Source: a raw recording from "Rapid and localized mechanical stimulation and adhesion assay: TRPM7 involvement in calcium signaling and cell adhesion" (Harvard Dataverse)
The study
The authors briefly vibrate the gel beside human umbilical vein endothelial cells (HUVECs) with a glass probe and image calcium. One series varies gel coating; the other compares siRNA against the ion channel TRPM7 with non-targeting siRNA.

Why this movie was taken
It is one of many single-field recordings in the siRNA series, collected in numbers because cells vary; it was not picked as an example. Cells received TRPM7 siRNA 2 days earlier and sit on fibronectin-coated 20 kPa polyacrylamide at 37 C. Left: DIC. Right: YPet/ECFP ratio of the Cameleon sensor (higher = more calcium; blue <=1.5, cyan 2.0, green 2.7, yellow 3.7, red >=5). Brightness follows sensor fluorescence; colour in dim areas is unreliable. Widefield, 40x, about 0.4 µm per pixel (inferred). 26 unevenly spaced frames over 520 s: every 30 s for frames 1-6 (0-150 s), about 4-7 s apart from frame 7 (237 s) to frame 18 (293 s), then 17 s and 30 s apart. The stimulus falls in the unfilmed gap between frames 6 and 7; vibration is not filmed and probe position is not logged. Fluorescence is smoothed and background-subtracted, without bleach or drift correction.

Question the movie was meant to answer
Does the calcium ratio in a TRPM7-siRNA cell differ before and after local vibration of the gel and, if so, where and when?

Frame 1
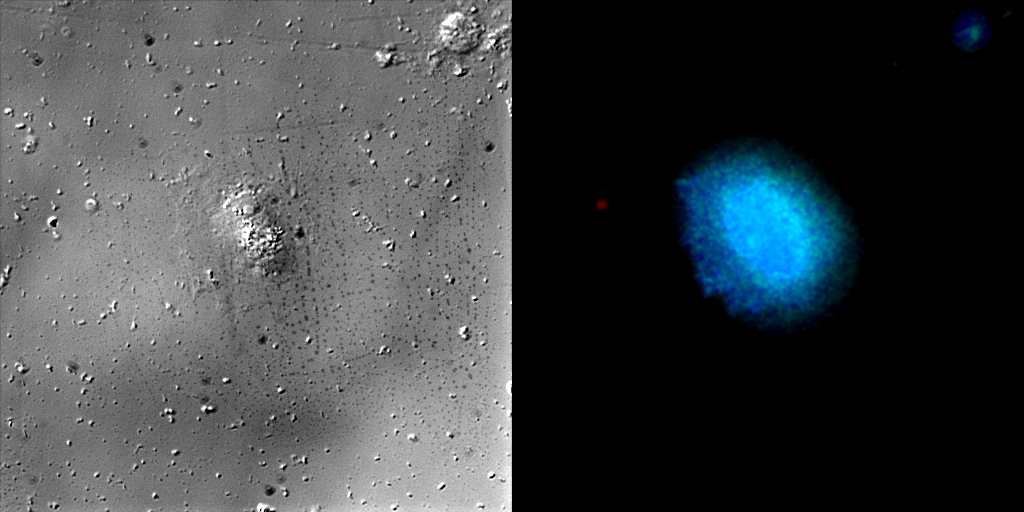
A lone endothelial cell sits at rest on a soft gel, its calcium low before any mechanical challenge. HUVECs line vessels, where flow and stretch load them, and calcium helps turn such forces into changes in contraction, adhesion and signalling. Here integrins grip fibronectin on the gel, so a vibration should tug on the adhesions and the actin attached to them. In other work, such pulling can open mechanosensitive channels. TRPM7, permeable to calcium and magnesium, is one candidate; entering calcium may trigger further release from the endoplasmic reticulum before pumps clear it. The siRNA should have depleted TRPM7, but how much remains in this cell is unknown, and other channels could still respond.

The cell is attached and spread, with a thick, granular centre, probably nucleus and crowded organelles, thinning into a barely visible lamella. Cameleon, in which calcium-bound calmodulin folds onto its M13 partner and raises FRET, reads just under 2 across the centre, with no hot spot or wave. The ratio looks lower along one flank and slightly higher at the opposite rim, but the sensor is dim there, so neither is a secure calcium gradient. A rounded cell in the far corner contributes little signal. One frame cannot exclude spontaneous oscillations; the following baseline frames will test that.

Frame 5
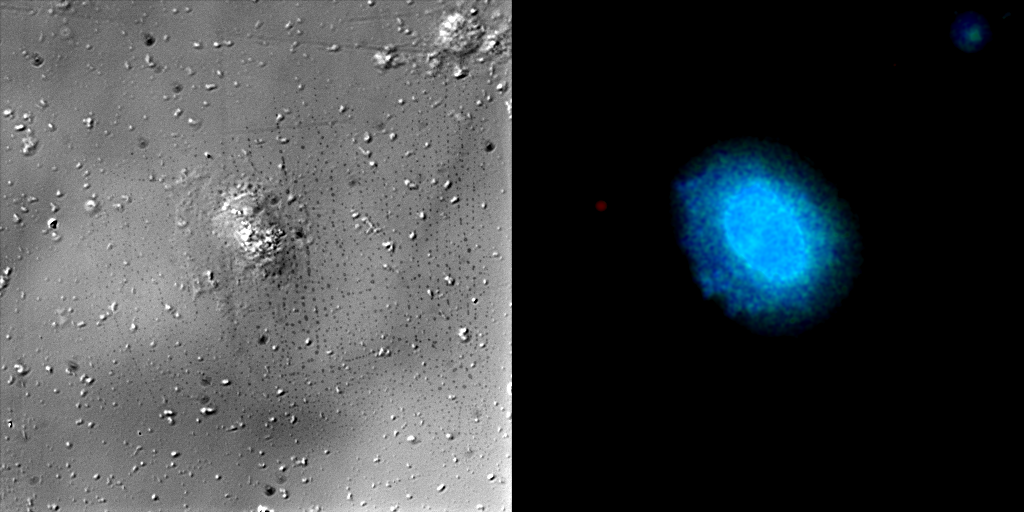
The endothelial cell stays at calcium rest, with no spontaneous transient in any of the five baseline frames so far. Cameleon stays just under 2 across the thick centre, and the small patches that shift within it are no larger than frame-to-frame flicker. Resting calcium is a balance: in endothelial cells generally, a slow leak across the plasma membrane and out of the endoplasmic reticulum is offset by PMCA and SERCA pumps, which probably hold the level here too. The cell also keeps its spread outline, with no visible retraction; the slightly changed DIC texture of its centre could be organelle movement or a small focus shift.

This weakens the earlier worry about oscillations, though at the stated 30 s spacing (putting this fifth frame near 120 s, not 83 s) a brief spike could be missed. The quiet baseline does not show whether TRPM7 is depleted, but it gives a steady reference for the vibration.

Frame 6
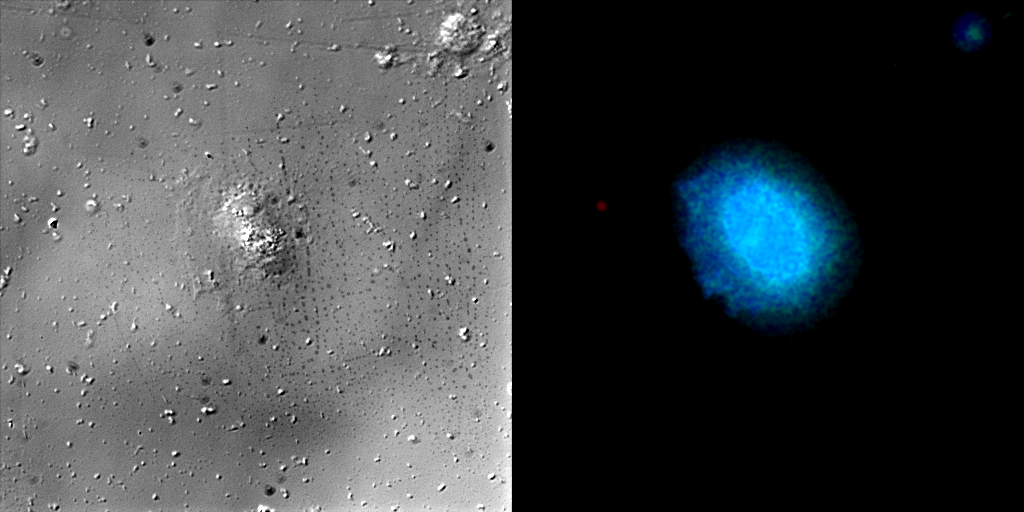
The endothelial cell stays at calcium rest through its sixth and last baseline frame (about 150 s on the stated schedule). Cameleon still reads about 1.84 across the thick centre, so leak and pumping remain in balance as far as this sampling can show. The flank that looked lower has stayed near 1.77 and the opposite rim near 1.85 through all six frames. This difference is therefore not flicker; a fixed offset where the sensor is dim explains it more easily than a calcium gradient, though a small standing gradient is not excluded. The cell's outline, including the small notch in its edge, holds, so there is no sign of retraction or of a contraction large enough to move the margin.

This steadiness means that a clear rise in the next frame would be hard to blame on a drifting baseline. However, the vibration falls in the unfilmed gap of about 87 s that follows. Depending on when it was applied, a fast calcium entry, and where it began, could be missed.

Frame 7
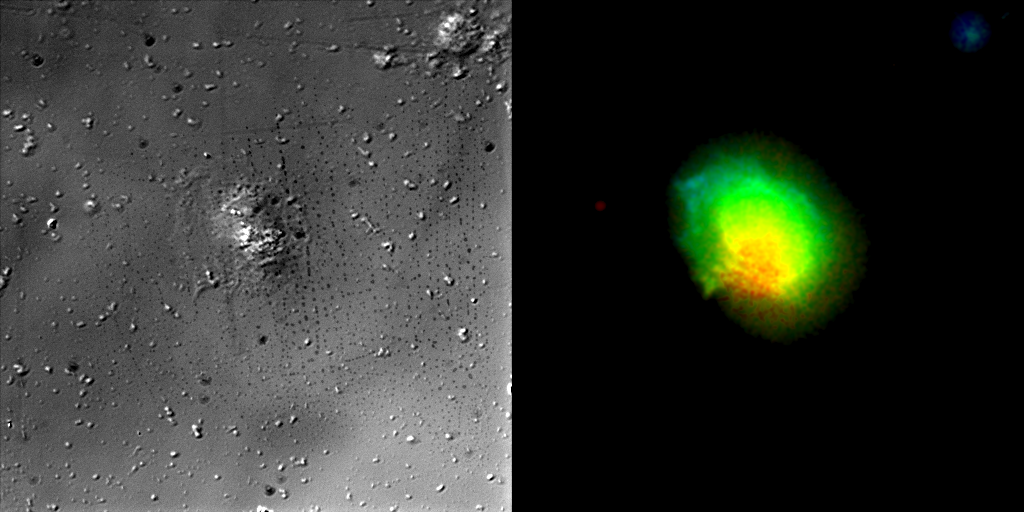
The endothelial cell has left rest: cytosolic calcium is raised throughout it, but very unevenly. Cameleon has climbed from 1.84 to about 3.4 across the central oval and about 4.1 in the cytoplasm just inside the margin beside the notch, more than twice its resting value. It falls away steadily with distance to about 2.5 on the opposite flank, still over a third above rest there. This first post-vibration frame (237 s on the stated schedule) follows an uneventful baseline, so vibration is the likely trigger, though timing alone cannot prove it.

In HUVECs vibrated this way, chelating outside calcium abolished the response in most cells and blocking stretch-activated channels reduced its spread (PMC3203865), so entry beside the notch is a likely start. The onset was not filmed. TRPM7 siRNA did not abolish the response, but residual TRPM7 or other channels could carry it.

On this same side the cell has lost ground. The thin sensor-filled margin next to the notch has drawn back by up to about 5 µm along some 20 µm of edge, leaving the notch's corner as a pointed spur and granular cytoplasm behind it, while the rest of the outline holds. The vibration may have pulled adhesions loose, or calcium-driven actomyosin may have contracted there; the gap hides which came first.

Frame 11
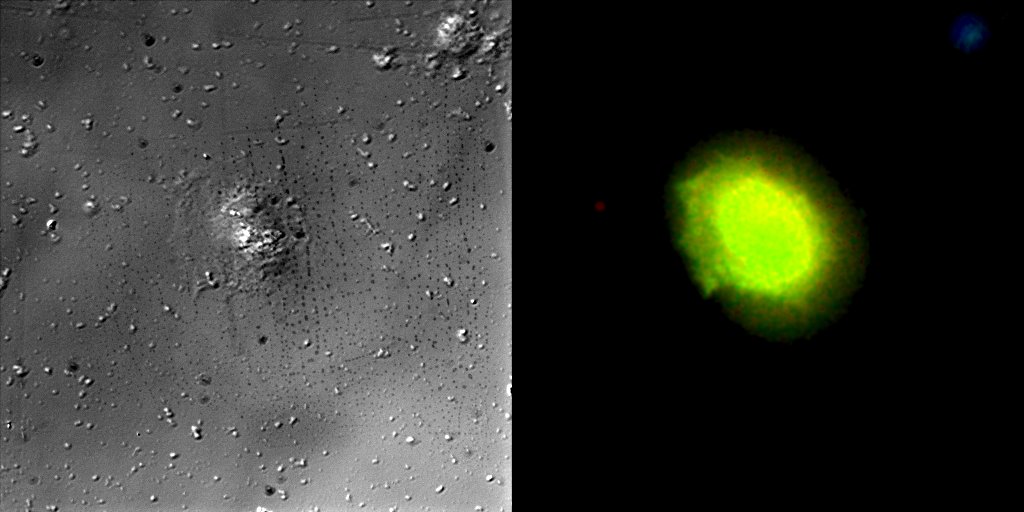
The endothelial cell completes a calcium wave, then starts clearing it. Within one frame (about 4 s on the stated schedule), the rise that was strongest near the notch engulfs the body: Cameleon reaches about 4.6-4.7 there, while the opposite flank lags near 4.0 and peaks a frame later near 4.1, when the body is already falling. The previous frame therefore caught a rise still spreading, and slow clearance does not explain the hot side well; the notch side was probably nearer the origin. The level reached at mid-cell in that frame has crossed at least 25 µm more by the next, so the wave moved at roughly 6 µm/s or faster. Such spread fits endoplasmic reticulum release through IP3 receptors, each region triggering the next: in HUVECs vibrated this way, emptying the stores or blocking phospholipase C left mostly local responses (PMC3203865). Diffusion or entry along the membrane could contribute.

Over the next three frames (about 14 s) the body falls almost evenly, to about 3.4, still well above rest. Removal now outpaces supply everywhere, presumably by SERCA and PMCA with help from mitochondria. The margin beside the notch draws back slightly further, to about 6 µm at most, while the spur stays put and the rest of the outline holds.

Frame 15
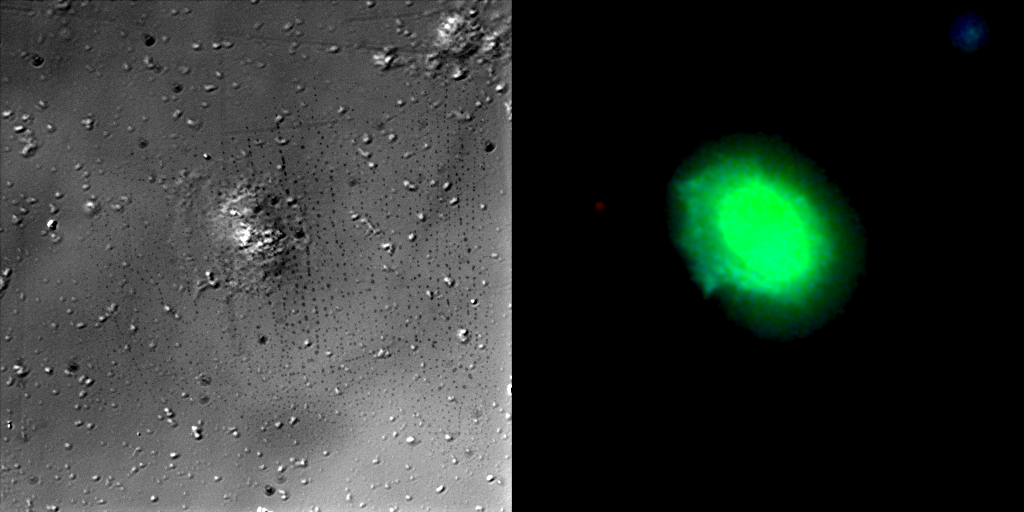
The endothelial cell keeps clearing its calcium, and all its regions recover together. Over about 21 s (stated schedule), Cameleon in the central oval falls smoothly from about 3.4 to 2.5, and the thinner cytoplasm beside the notch from about 3.3 to 2.4. The cytoplasm reads lower throughout, but it also read lower at rest; relative to its own resting value, each region has come down to about 1.33-1.34 times rest. Only the far flank trails slightly, near 1.36, as expected where the wave arrived last.

The oval is probably the nucleus with cytoplasm above and below it. Nuclear calcium decays more slowly than cytosolic calcium in heart muscle cells (PMC6373492) but leaves the nucleus freely in hippocampal neurons (PMC1950097); here no nuclear delay shows, though widefield blur and frames 4-7 s apart could hide a short one. The fall follows a single exponential with a time constant near 22 s, as if one removal rate, presumably SERCA and PMCA combined, governed the whole cell.

No second rise interrupts the fall, so any continuing entry or release is outweighed by removal. The margin beside the notch stays drawn back, neither retreating much further nor spreading again.

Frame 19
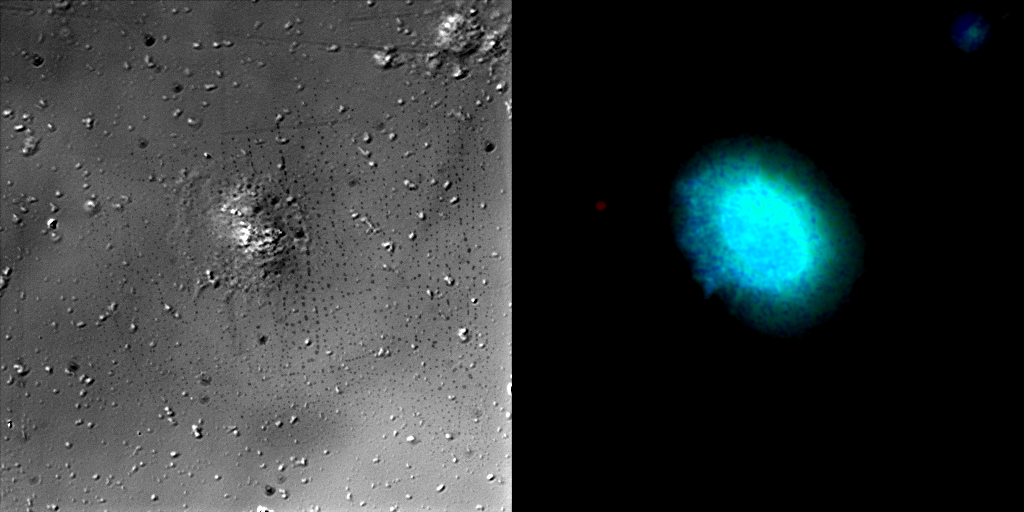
The endothelial cell has nearly brought its calcium back to rest. Over the next three closely spaced frames and one about 17 s later (roughly 310 s on the stated schedule), Cameleon in the central oval falls from about 2.5 through 2.2 to just under 2, still some 8% above its pre-vibration 1.84. The last step looks largest only because its gap is longer; the fall per second is slower. That slowing is in proportion to the calcium left to clear, continuing the same exponential with a time constant of 22-24 s, and shows no sustained entry large enough to hold a plateau.

The cytoplasm beside the notch (about 1.9) and the opposite rim (about 2.0) still differ, but each stands 6-10% above its own resting value. The contrast therefore matches the offset seen before vibration, most simply a fixed sensor or thickness effect rather than regions clearing at different speeds.

The margin beside the notch is still drawn back by about 6 µm at most. Calcium is almost back to rest but the edge has not recovered, so the retraction does not depend on calcium staying high. The remaining outline is spread as before. Later frames must show whether calcium reaches rest and stays there.

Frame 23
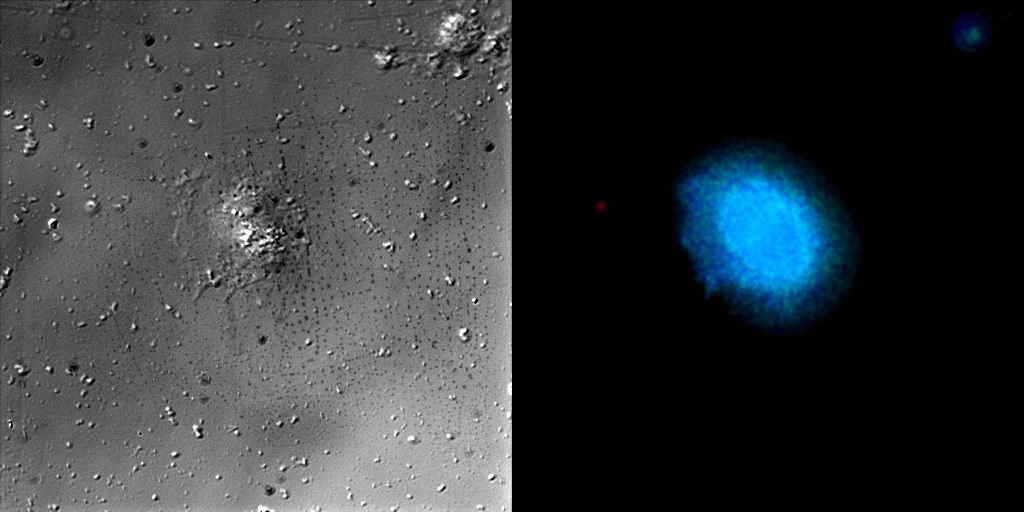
The endothelial cell finishes clearing its calcium and then holds its resting level. In the first 30 s (to about 340 s on the stated schedule), Cameleon in the central oval drops from about 2.0 to 1.88. It reaches 1.84, its pre-vibration value, by about 370 s and stays there through about 430 s. The cytoplasm beside the notch, the flank and the opposite rim also return to their own resting values. Leak and pumping therefore settle at the same balance as before, with no undershoot of the kind that lingering calmodulin-activated PMCA or refilling stores could leave, and no sign that bleaching has shifted the ratio.

No second transient appears, though 30 s sampling could miss a brief one.

The edge does not return with the calcium: the margin beside the notch remains drawn back, with only fine threads reaching out from it. On the neighbouring flank, the margin now bulges outward by about 2 µm, and a thin ridge sharpens along it in DIC. This is probably a small ruffle or protrusion, so the cell may be starting to reshape its edge, although a faint line was already there and focus has shifted a little.

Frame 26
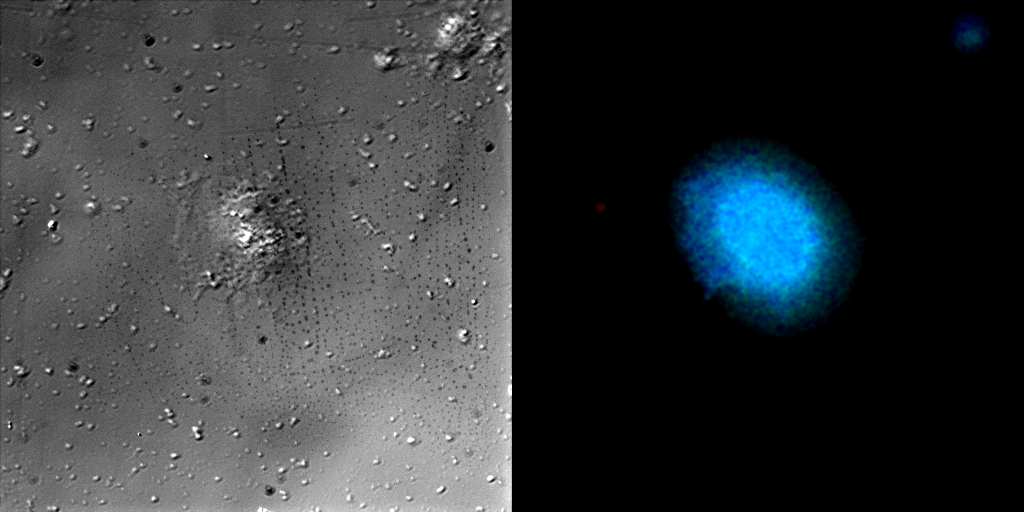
The endothelial cell stays at calcium rest to the end of the movie, without a second transient in any of the last frames (about 430-520 s on the stated schedule). Cameleon in the central oval holds at 1.82-1.83, within 1% of its value before vibration, so leak and pumping are balanced at the old level after a single wave. The flank (1.77) and opposite rim (1.85) also read as they did at the start, which marks their difference as a standing offset rather than a trace of the response.

The lasting change is in shape. The margin beside the notch, where calcium was highest first, is still drawn back by about 6 µm at most, nearly five minutes after this was first seen, and the spur at the notch's corner remains. The small bulge on the neighbouring flank persists. Granules in the centre shift a little in DIC, and the last frame is slightly softer in focus, but the rest of the outline stays spread.

This TRPM7-siRNA cell therefore shows one post-vibration transient, strongest first near the notch, and a local retraction on that same side. TRPM7's contribution needs knockdown data and non-targeting controls.

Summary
An endothelial cell keeps resting calcium low by balancing leak against SERCA and PMCA pumps. Pulling on its adhesions can upset that balance through mechanosensitive entry, amplified by release from the endoplasmic reticulum; in HUVECs vibrated this way, both were needed for a whole-cell response (PMC3203865). On the stated schedule, this cell rested with Cameleon at 1.84 and no visible transient from 0 to 150 s. At 237 s, in the first frame after the unfilmed vibration, calcium was already rising unevenly: about 4.1 beside the notch, but only about 2.5 on the opposite flank. One frame later (about 4 s) the body reached 4.6-4.7, and the far flank peaked in the next near 4.1. Removal then outpaced supply everywhere at nearly the same relative rate (time constant about 22 s): the central oval fell to 3.4 at 255 s, 2.5 at 276 s, just under 2 near 310 s and its resting 1.84 by about 370 s, where it stayed within 1% to 520 s. No second transient appeared. The margin beside the notch had drawn back by up to about 5 µm in the first post-vibration frame, reached about 6 µm, and did not recover; the rest of the cell stayed spread. The pumps and release channels are inferred from other work.

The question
Yes for before and after, partly for where and when. Frames 1-6 (0-150 s) are steady at 1.84, whereas frames 7-9 (from 237 s) show a rise to about 4.6, two and a half times rest, strongest first toward the notch and later on the opposite flank. Frames 10-20 show recovery, and the last frames match the baseline, with no undershoot. Onset, starting point and distance from the probe remain unknown because the stimulus was not filmed or located. Vibration is the likely cause, not a proven one: another TRPM7-siRNA cell from the same day shows a local calcium rise before its stimulus. One cell cannot show what TRPM7 contributes. A non-targeting cell from the same day answered with only a brief local rise, and other recordings in both groups show local, late or no responses, so cells vary widely; knockdown was not measured here.

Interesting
1. Calcium rose first toward the notch and crossed the cell within about two frames, at roughly 6 µm/s or faster. This could be a store-release wave starting near the strained side. The order is secure, the mechanism in this cell is not. Test: log probe position, image faster, and compare calcium-free medium with IP3-receptor block or store depletion.

2. The edge retracted where calcium was highest first, along some 20 µm, and stayed back after calcium had returned to rest. The strain may have torn adhesions, or local actomyosin may have contracted. The retraction is secure, since the margin elsewhere held; its cause is not. Some sensor was also lost at the hot edge of the same-day non-targeting cell. Test: gel-embedded beads for traction, labelled paxillin and actin, myosin inhibition, and sham probe placement.

3. The central oval, probably the nucleus, cleared in step with the cytoplasm once each region was compared with its own resting ratio. Calcium may leave the nucleus freely here, so the nucleus would see a signal as short as the cytoplasm's. Moderately sure; widefield blur mixes the two. Test: nuclear and cytosolic sensors with a nuclear stain, imaged confocally.

